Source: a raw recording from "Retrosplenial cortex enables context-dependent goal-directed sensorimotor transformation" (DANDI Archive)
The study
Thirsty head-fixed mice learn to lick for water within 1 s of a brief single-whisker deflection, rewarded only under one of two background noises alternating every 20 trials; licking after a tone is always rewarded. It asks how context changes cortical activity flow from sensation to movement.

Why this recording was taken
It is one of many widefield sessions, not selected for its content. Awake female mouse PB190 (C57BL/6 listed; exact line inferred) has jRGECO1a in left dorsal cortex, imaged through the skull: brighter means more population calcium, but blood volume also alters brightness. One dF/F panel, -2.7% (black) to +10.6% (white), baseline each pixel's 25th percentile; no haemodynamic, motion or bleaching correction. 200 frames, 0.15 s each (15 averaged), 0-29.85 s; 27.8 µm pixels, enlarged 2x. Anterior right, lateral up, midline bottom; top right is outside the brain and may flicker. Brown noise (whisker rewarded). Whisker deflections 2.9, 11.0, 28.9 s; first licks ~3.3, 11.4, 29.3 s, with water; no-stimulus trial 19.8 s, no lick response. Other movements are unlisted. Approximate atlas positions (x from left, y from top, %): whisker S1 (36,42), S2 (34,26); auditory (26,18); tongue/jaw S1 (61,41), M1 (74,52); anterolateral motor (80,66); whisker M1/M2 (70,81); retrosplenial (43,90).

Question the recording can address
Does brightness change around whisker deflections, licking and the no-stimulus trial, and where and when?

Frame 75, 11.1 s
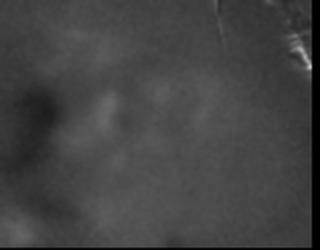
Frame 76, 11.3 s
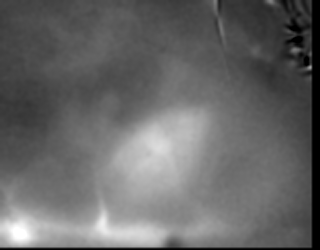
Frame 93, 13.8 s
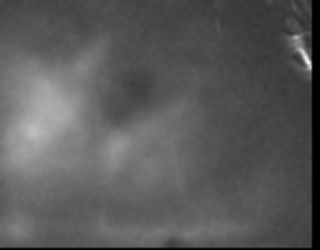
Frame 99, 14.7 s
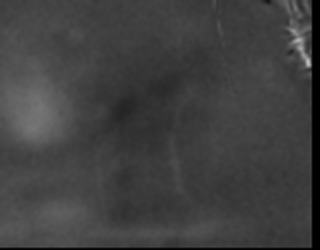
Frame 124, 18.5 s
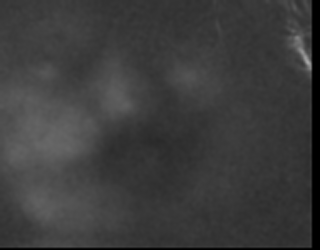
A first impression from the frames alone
Visual cortex repeatedly falls silent and recovers within 0.15-0.3 s, possibly as an undersampled fast rhythm. Frames and notes: posterior cortex reaches the display floor at about 7.95, 8.4, 15.6-15.75, 19.65, 20.1 and 20.4-20.6 s, nearly recovering between some of these dips. Other drops come at 1.8, 27.3 and 28.9 s. Established knowledge: calcium clearance cannot push signal below the quiet level, and blood volume usually changes more slowly. Inference: the population alternates between synchronized firing and silence. Each sample averages 0.15 s, so a rhythm near 5 Hz would be aliased and the visible flicker need not be its true rate. The background mentions no stimulus that would cause it.

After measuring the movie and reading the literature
Brief dark dips flicker across visual cortex
In one recording the calcium signal over a mouse's presumed visual cortex repeatedly drops for about 0.15-0.3 s and recovers; this looks like the brief pauses already known from resting mouse visual cortex, but neither silence nor a rhythm can be shown at this sampling.

Two parts of the first reading fail or cannot be tested. 'Silent' has no basis, because zero is a 25th percentile and the floor is a display limit. A rhythm was tested for and not found: the main movie has 10 strict troughs against 8.4 expected from phase-randomised traces with the same spectrum (p = 0.30), no dip-peak asymmetry worth the name and no alternation. Spikes, pupil, face and the 100 Hz frames were not available.

What is seen is still real. Presumed visual cortex drops for one or two 0.15 s frames and comes back, for example three times between 19.65 and 20.7 s, by at least 2.5% between frames. Somatosensory and motor cortex hardly move then (0.12-0.17 against 1.58). Of ten strict troughs, nine have no anterior counterpart and seven are absent from all four sensorimotor patches; one is global, at a whisker stimulus and lick. Posteromedial cortex joins in six of ten, so 'often' is fair.

Posterior-local troughs appear in three of four other calcium movies, all from other mice, but not in this mouse's second clip. Only PB185 shows the same large black patch. Nor is visual cortex always special: in PB185 and the second PB190 clip motor cortex has far more troughs (19 and 23).

The tdTomato control has no posterior trough, and the test would have found them: adding the main movie's fast signal at half strength gives four. Blood volume or lamp flicker is therefore unlikely, with the limit of one control clip.

Could the processing have made it? Averaging 15 frames cannot create a local drop, and the same averaging leaves tdTomato smooth. It does hide the true timing: 5 Hz is above the 3.3 Hz limit, would be aliased and shrinks to about 0.4 of its size (simulation). Clipping exaggerates blackness and trims depth. The 30 s excerpt, one of many, may be unusually rich. A single pause of 0.2 s with a fast jRGECO1a decay reproduces the two-frame shape, though a slow decay would not.

The best account is inferred: synchronous quiet-state fluctuation of a known kind, about 70%, and the 3-6 Hz rhythm specifically about 40%. V1 of waking, immobile mice shows such epochs with 50-150 ms non-spiking periods (PMC6367010), and widefield voltage imaging shows 5-Hz bouts in V1 with retrosplenial cortex (PMC12894671). Suppression driven by eye movement or light remains open. The source-paper passages read do not mention it. What is left as new is only a set of single, unaveraged examples in this task.

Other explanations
(a) Irregular, aperiodic synchronised fluctuation or local down-like pauses: about 30% (inside the 70% above); equal to chance for its own spectrum, so no discrete event type is needed.
(b) Haemodynamics: <5% for the fast dips; 0 posterior tdTomato troughs with a sensitive test, but one control mouse, one clip. May lower the slower baseline after bright bouts (inference).
(c) Illumination, display or frame fault: <3%; anterior cortex steady in 9 of 10 main-movie troughs.
(d) Motion: about 3%; no vessel or edge pattern in the dips.
(e) Eye movement, blink or stray-light driven suppression: about 15%; untested, no eye data. A partly spared core at 20.1-20.25 s and a ring at 28.2 s in PB187 are compatible.
(f) Literal silence: undecidable, no zero-firing reference.

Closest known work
Nearest opened: PMC6367010 (keyword passages): V1 of behaving mice, 3-6 Hz epochs in waking immobility, non-spiking periods 50-150 ms. Same: area, brief pauses. Differs: electrodes, rhythm resolved, state known.
PMC12894671 (keyword passages): widefield voltage, spontaneous and evoked 5-Hz bouts in V1; for evoked bouts, co-occurrence in RSC and no other region detected. Differs: voltage, corrected for blood; here posteromedial cortex joins only 6 of 10.
PMC7758730 (keyword passages): widefield GCaMP in tasks, 3-6 Hz power falls with engagement, global and largest in somatomotor cortex. Differs: power statistics, no single dips described in the passages read.
PMC8018737 (keyword passages): familiarity-evoked 5-Hz V1 oscillation, stimulus-driven.
PMC6181368 (keyword passages): jRGECO1a kinetics.
Einstein 2017 (PMC5444194) and Nestvogel & McCormick 2022 (PMC8815448) could not be opened.
Left as new: only single, unaveraged jRGECO1a examples in this whisker task.

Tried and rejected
Excess of dips over chance: none in any calcium movie (p = 0.30 main, 0.91, 0.45, 0.10, 1.0). Dip-over-peak asymmetry: strict test 10 dips v 7 peaks, looser 16 v 14, skew 0.08. Alternation in the autocorrelation: none. Visual specificity as a general rule: rejected; in PB185 and the second PB190 clip M1 has 19 and 23 troughs against 4 and 1 in visual cortex. Constant visual-retrosplenial coupling: rejected (6 of 10). Low anterior activity as a trigger: not consistent. The no-stimulus mark (19.8 s) as a cause: the 19.65 s dip precedes it. Floor count for PB187: unusable, black left margin. Searches for local OFF periods in awake widefield calcium found nothing closer.

